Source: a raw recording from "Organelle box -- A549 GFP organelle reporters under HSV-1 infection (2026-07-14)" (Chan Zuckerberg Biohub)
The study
Live A549 human lung adenocarcinoma cells, each well carrying one GFP-tagged organelle marker, are left uninfected or infected with mCherry-tagged herpes simplex virus 1 (MOI 3) and imaged on a spinning-disk confocal every 3 h.

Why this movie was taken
It is one of 18 uninfected control fields (wells A2, B2) for this marker, to compare with 32 infected fields (wells C2, D2). It was not chosen for what it shows. Four panels of one field: top left, GFP-tagged EDC4 (a P-body marker), as a maximum projection that may not span the cells' whole depth; top right, label-free phase, one plane; bottom left, viral mCherry channel, one plane; bottom right, Hoechst (DNA), one plane. The marker name is doubtful: the archive's lines may have been swapped, and it may be ATG101 (autophagosome formation sites). 7 frames at 0, 3, 6, 9, 12, 15 and 18 h after virus was added to the infected wells; 0.351 µm per pixel. Fluorescence has gamma 0.7 and fixed contrast; the brightest parts can saturate. Bleaching, drift and focus are uncorrected. Cells can move, divide or detach unseen between frames.

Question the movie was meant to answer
Without virus, how do the GFP marker's pattern, the cells and their nuclei look over 18 h, and does anything change?

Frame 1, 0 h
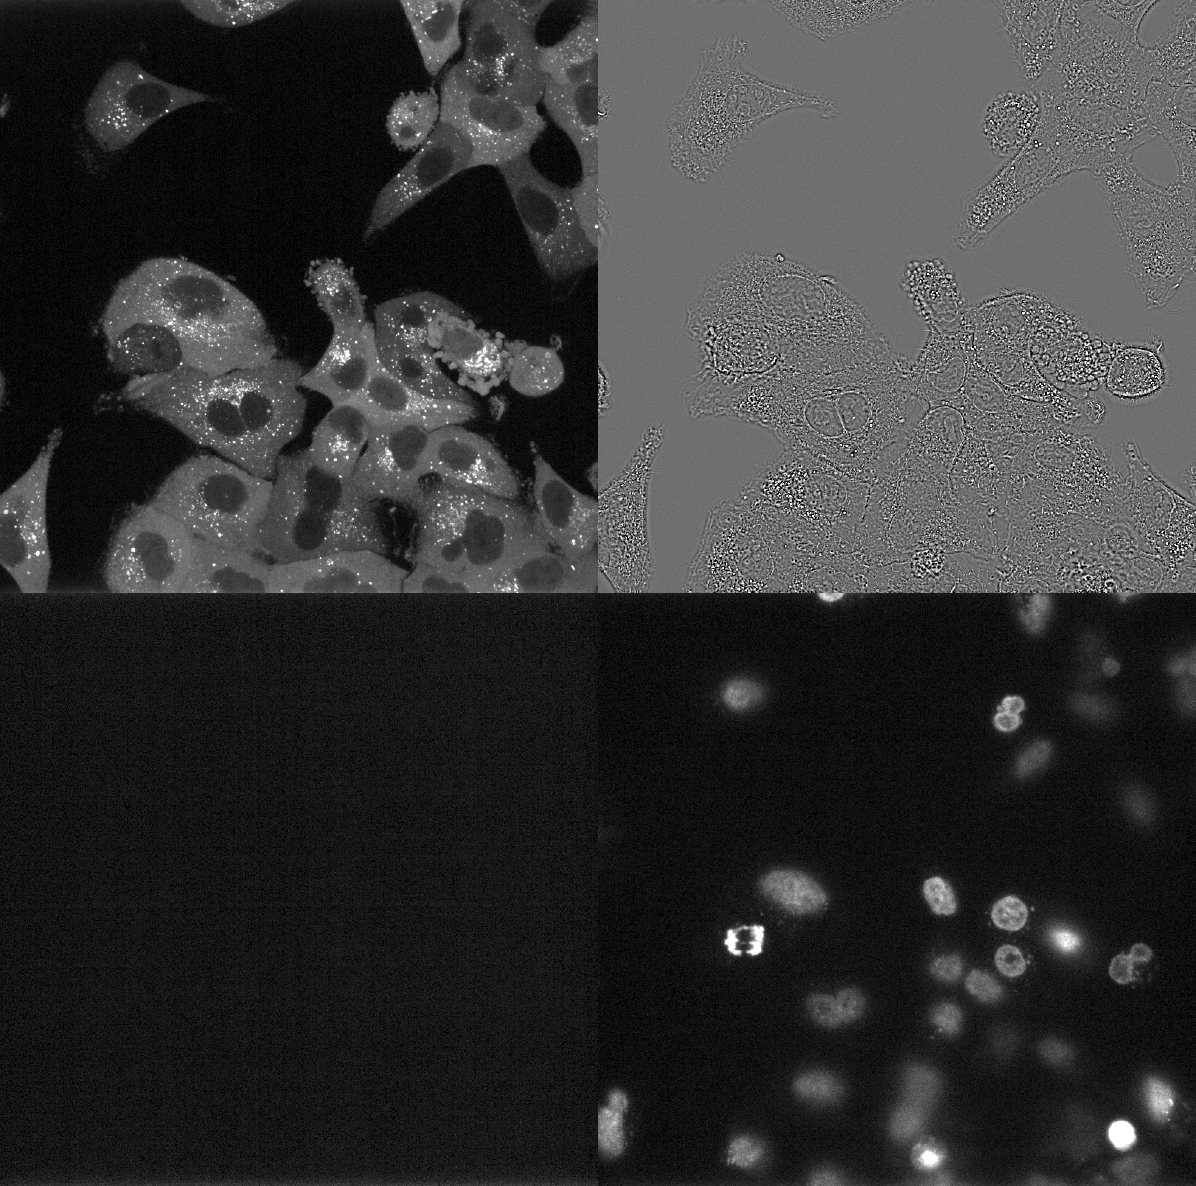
These A549 cells are epithelial-like lung cancer cells growing as loose islands, each carrying a GFP-tagged marker that divides between a soluble cytoplasmic pool and bright puncta. If it is EDC4, the puncta are P-bodies, condensates where this scaffold gathers decapping enzymes and repressed mRNA. If it is ATG101, they would be sites where the ULK1 complex starts autophagosomes. Herpesviruses disturb both mRNA decay and autophagy, so this virus-free field measures how much the system changes on its own.

At the start, the cytoplasm holds diffuse marker, the nuclei exclude most of it, and many cells contain dozens of puncta, often crowded beside the nucleus; one isolated cell has about 40. In U2OS cells, EDC4 antibody marked about 4 P-bodies per cell in G1 and 7 in S/G2 [PMC3534667], so the count leans away from P-bodies, though cell type and tagging could raise it. The mCherry channel is empty, as expected without virus.

The culture is proliferating: one rounded cell at the edge of the main island is in anaphase, its Hoechst-bright chromosomes in two parallel plates. Its diffuse marker is dimmer than its neighbour's, yet about ten distinct puncta lie over it, mostly on one side. That is unexpected for either candidate, since P-bodies dissolve in mitosis [PMC3534667] and autophagosome synthesis is reported to be repressed then [PMC7138195], although the projection may add puncta from the adjoining cell. A binucleate cell and lobed nuclei suggest earlier faulty divisions. Two very bright, condensed Hoechst bodies are probably dead or dying cells; a few rounded, blebbing cells may be stressed or only poorly spread.

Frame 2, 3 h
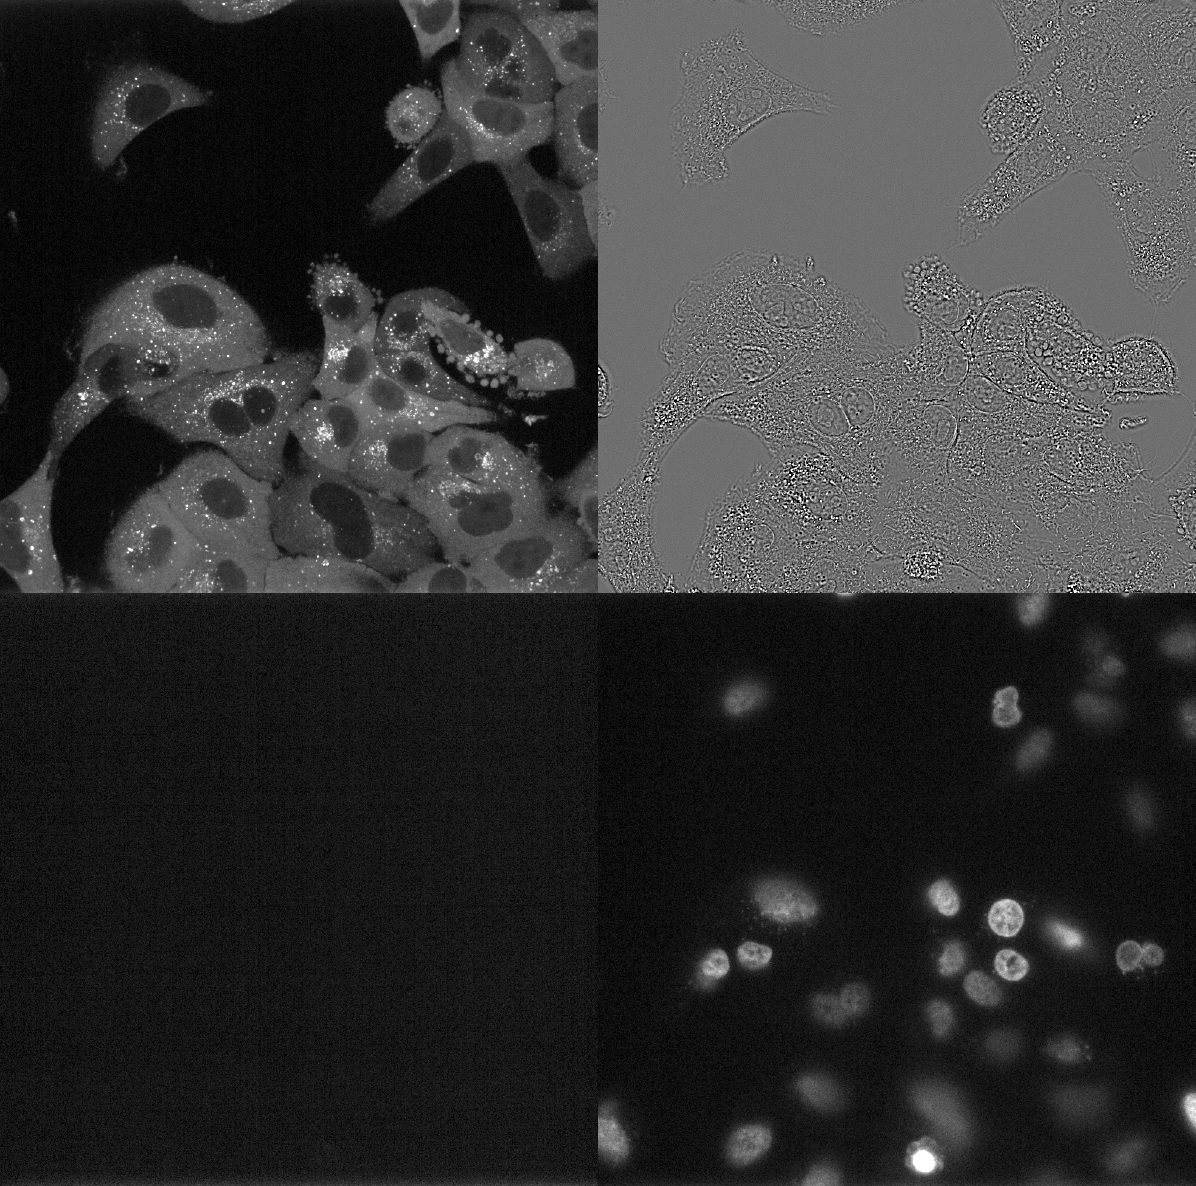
The dividing cell has finished mitosis and its daughters are back in interphase: two small, compact nuclei replace the anaphase plates. One daughter has flattened and stretched a process to a neighbouring cell, while the other lies against the large cell beside it, partly overlapping it. Both again exclude marker from the nucleus and hold bright puncta. The flattened daughter has puncta about as dense and bright as those over the anaphase cell, so this division gives no clear evidence that puncta dissolved and re-formed; some were probably inherited.

The island is also rearranging. Cells have spread into a gap in its lower part, and a very bright, condensed Hoechst body near there is gone, probably a dead cell that detached. One rounded cell has now spread a broad, flat edge, so it is viable. Its blebbing neighbour persists, with its clustered puncta, without obvious collapse.

Elsewhere the juxtanuclear clusters and diffuse pool are little changed, and the mCherry channel remains empty. In one lower-island cell, the cluster includes a ring about 2 µm across, a form that suits marker around a membrane compartment better than a solid condensate, though one ring cannot identify the marker.

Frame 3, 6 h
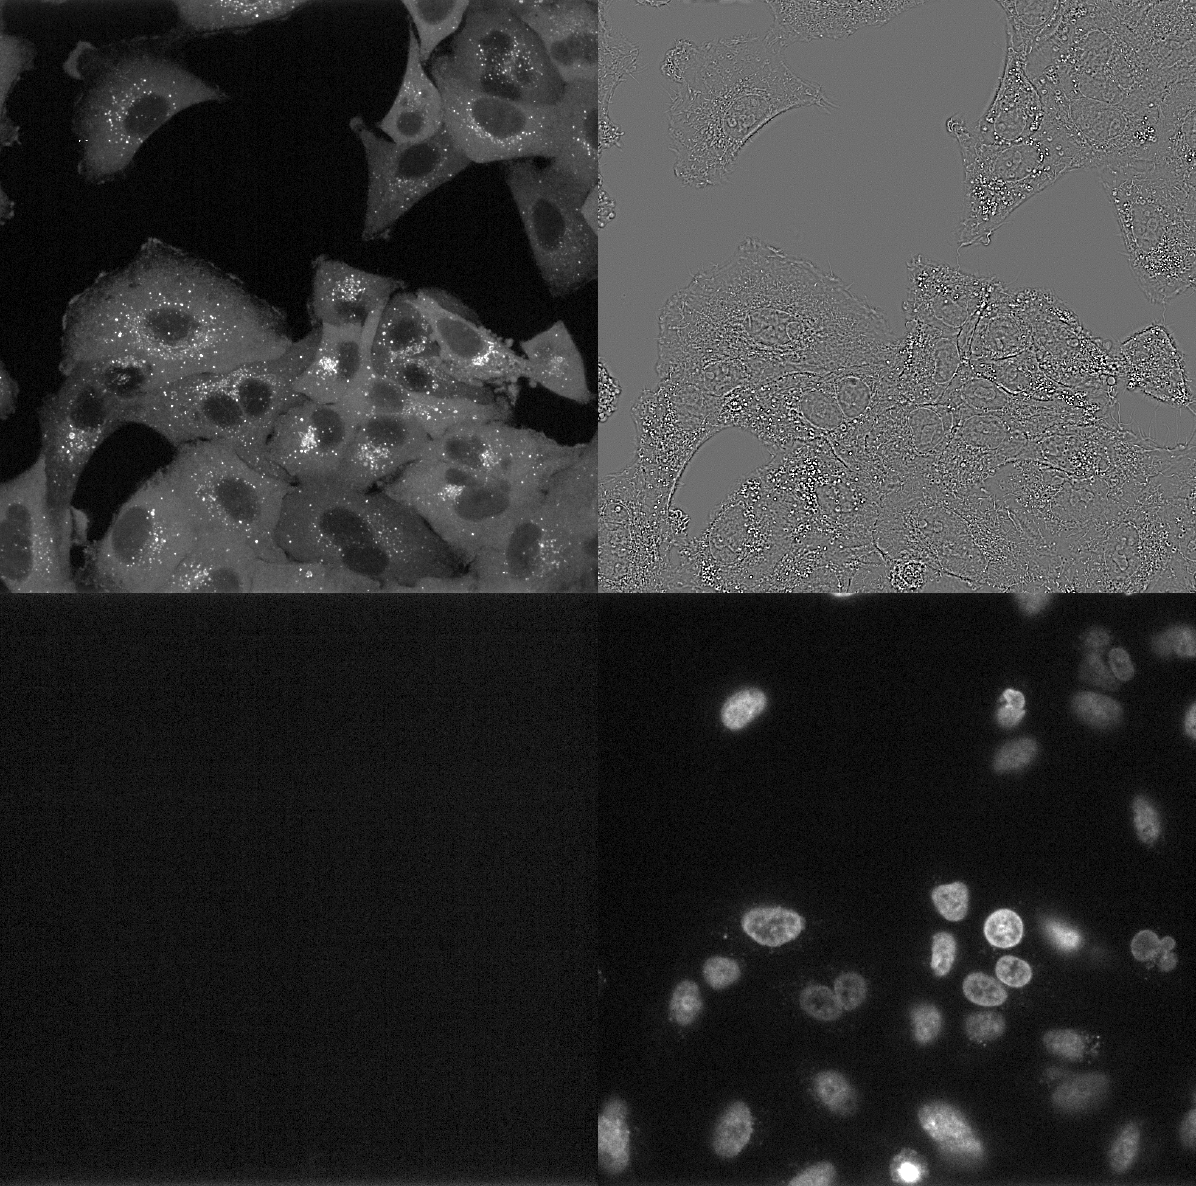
The cells are spreading and tightening the island, and much of the earlier blebbing proves reversible. Marker-filled cells cover about 62% of the field, up from about half at the start, although thin margins are also better captured here. The blebbing cell at the island's top has lost its blebs and flattened, keeping a compact cluster of puncta. Its elongated neighbour has far fewer blebs and now lies more smoothly among the other cells. In the upper island, the rounded, blebbing cell has stretched out despite its lobed nucleus. Blebs form where cortical contraction pushes membrane off the actin cortex, so renewed adhesion probably let these cells relax. Even the edge cell with several unequal nuclei persists and spreads.

The large cell beside the daughters pushes out a broad, ruffled margin, with puncta now surrounding its nucleus. The daughters are spreading, and their nuclei look larger, as in early interphase, though a focus change contributes. Elsewhere the juxtanuclear clusters persist, so this is a stable arrangement without virus. The marker's identity remains unresolved, and mCherry remains empty.

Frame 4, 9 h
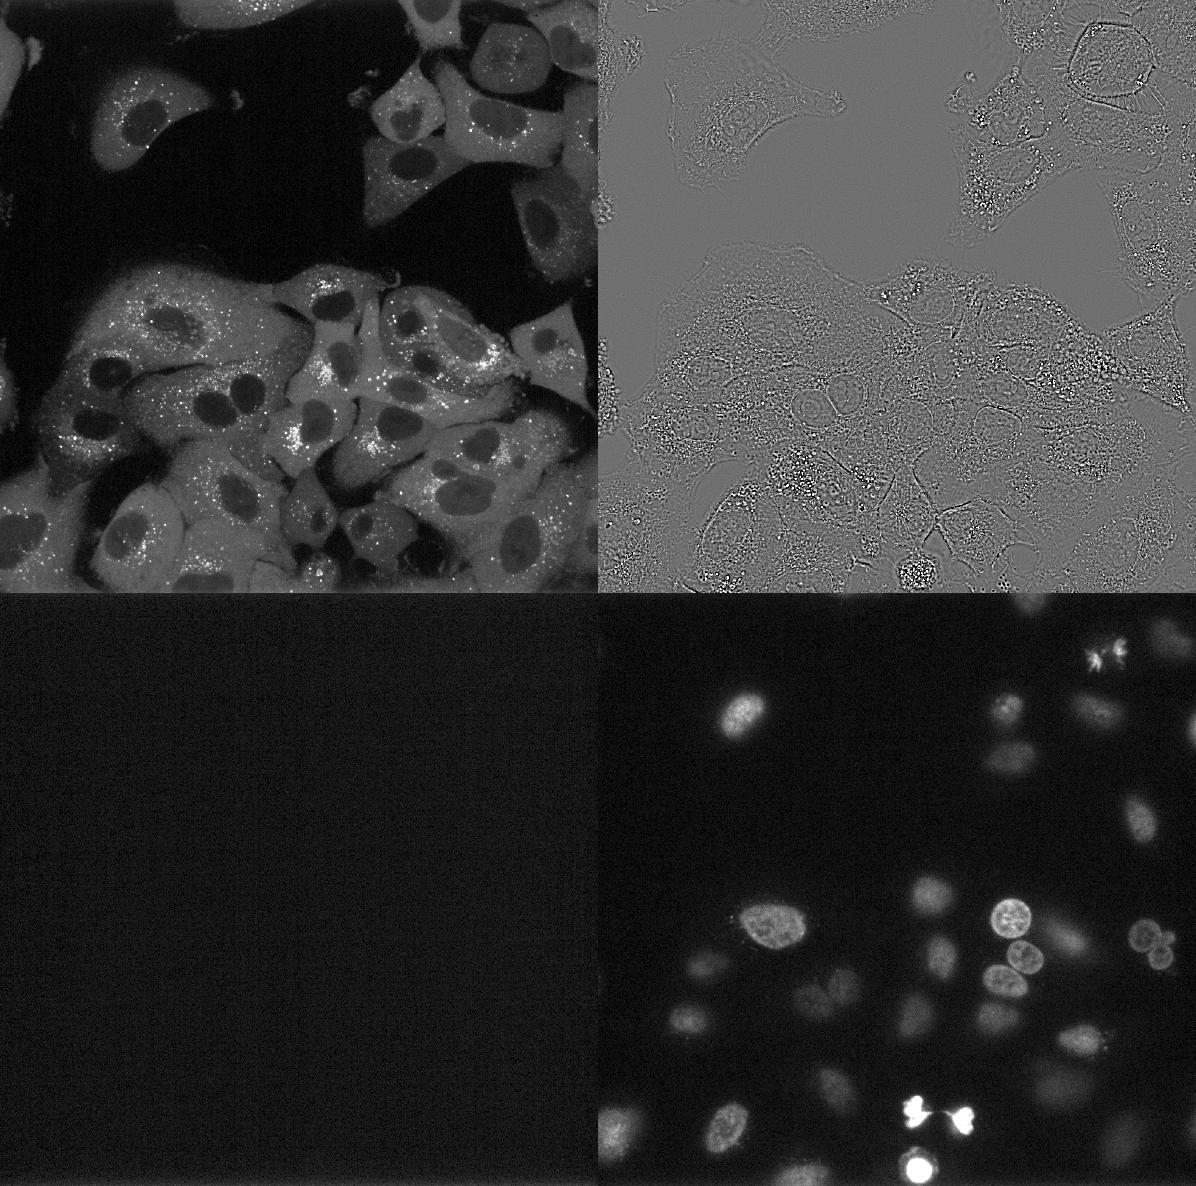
Two cells are dividing, and both show chromosome segregation errors, direct support for my earlier guess about how the abnormal nuclei arise. In the lower island, the dim cell with the large, lobed nucleus has cleaved into two bodies, but its condensed chromatin masses stay joined by a thin Hoechst-positive bridge. Fused or still entangled chromosomes probably form it; if it persists, it may break or block final separation. In the upper island, the cell with several nuclear lobes has rounded up on retraction fibres and is in anaphase, its chromosome masses irregular, with a fragment apparently lagging between them.

The anaphase cell has mostly diffuse marker: its clear puncta have fallen from about 26 at 6 h to about 4, faint and lying mostly between the chromosome masses. The bridged daughters contain about 12 clear puncta together, against about 18 in the mother, and the brightest are dimmer. They may be reassembling, as P-bodies do from late cytokinesis [PMC3534667], or may never have dispersed fully. Marker identity remains open.

Nearby, a small round cell with one condensed nucleus persists, probably dying. Elsewhere the juxtanuclear clusters remain; apparently lost thin margins reflect a focal shift, since phase still shows them. mCherry remains empty.

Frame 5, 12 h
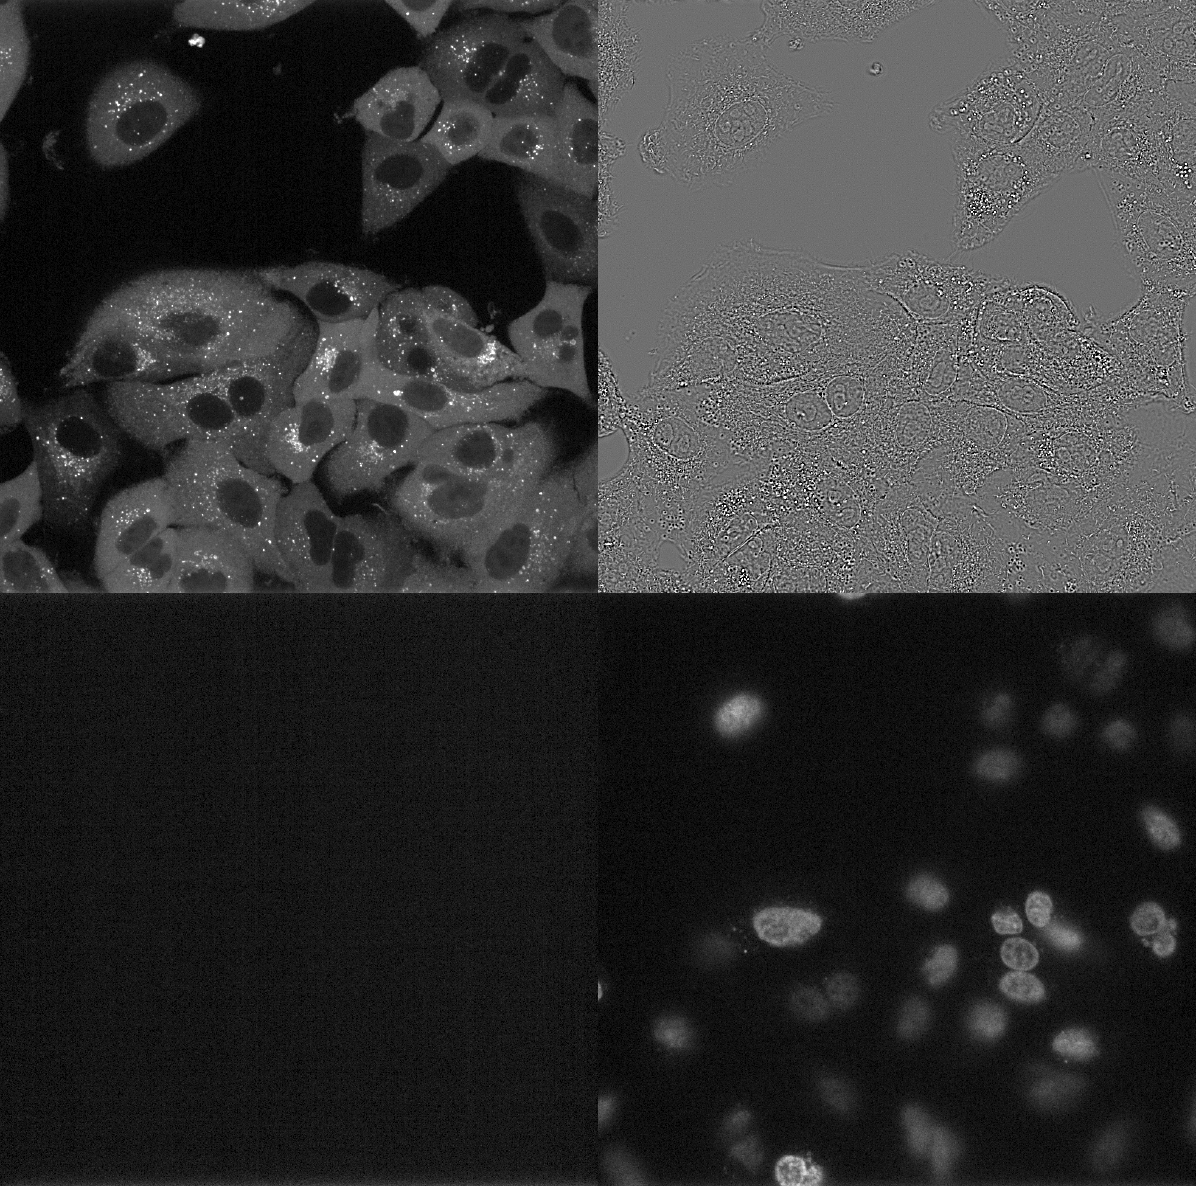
Division continues, and both faulty mitoses have returned to interphase. The bridged daughters in the lower island now have elongated, irregular nuclei almost touching, but a thin seam runs between them in phase and marker, favouring two tightly apposed daughters over one binucleate cell. Blurred Hoechst cannot show whether the bridge broke. The upper anaphase cell has become two large, adjoining nuclei; whether cytokinesis finished there is unclear. Its distinct puncta have returned, from about 4 to about 24, mostly beyond the outer sides of the nuclei, so their loss in mitosis was reversible.

At least three more cells probably divided unseen. In the upper island, two small cells with compact nuclei replace one larger cell. In the lower island, a single oval nucleus has become a close set divided by a seam, one side irregular, with puncta at opposite ends. At the lower island's top, a round, Hoechst-bright nucleus of about 170 µm² has been replaced by two smaller ones of about 80 and 120 µm². Interphase cells at 9 h thus entered and completed mitosis within 3 h.

The small round cell with condensed chromatin is gone, probably detached. Elsewhere juxtanuclear clusters persist, mCherry is empty, and marker identity remains unresolved.

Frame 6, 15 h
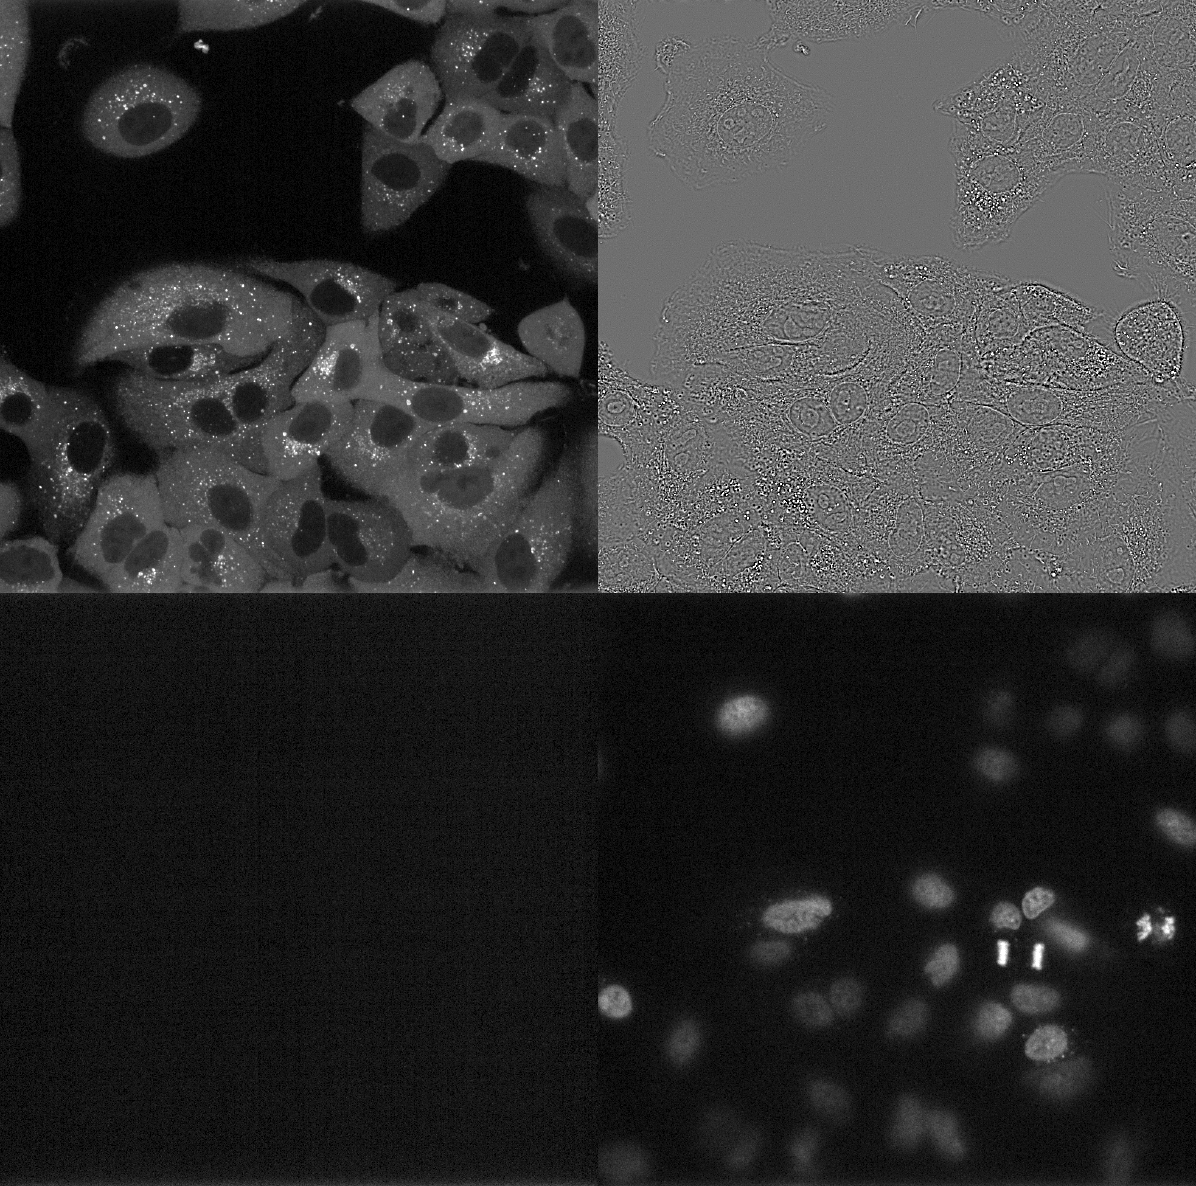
Proliferation continues, with one orderly and one disordered mitosis. At the top of the lower island, a cell with a round nucleus at 12 h is now in anaphase, its chromosomes in two clean parallel plates, beside the pair of small nuclei left by the unseen division there. Puncta are still visible over this cell, but the marker is projected and neighbours overlap it, so it does not show that puncta survive mitosis. At the island's edge, the cell with several unequal nuclei has contracted into a thick teardrop with ragged condensed chromosome masses and stray fragments, probably another faulty segregation. Its marker is nearly all diffuse: the few clear puncta it had at 12 h, about seven, have faded to faint ones. No neighbour covers most of this cell, so the loss is probably real.

The recent upper-island daughters have larger nuclei and keep their puncta. The formerly bridged pair's nuclei lie farther apart with an apparent boundary between them, again favouring two daughters.

A small cell, one of the daughters of the 0 h division, has slid about 19 µm along the large one, its puncta cluster travelling with its nucleus, so this arrangement survives migration. mCherry remains empty; marker identity remains open.

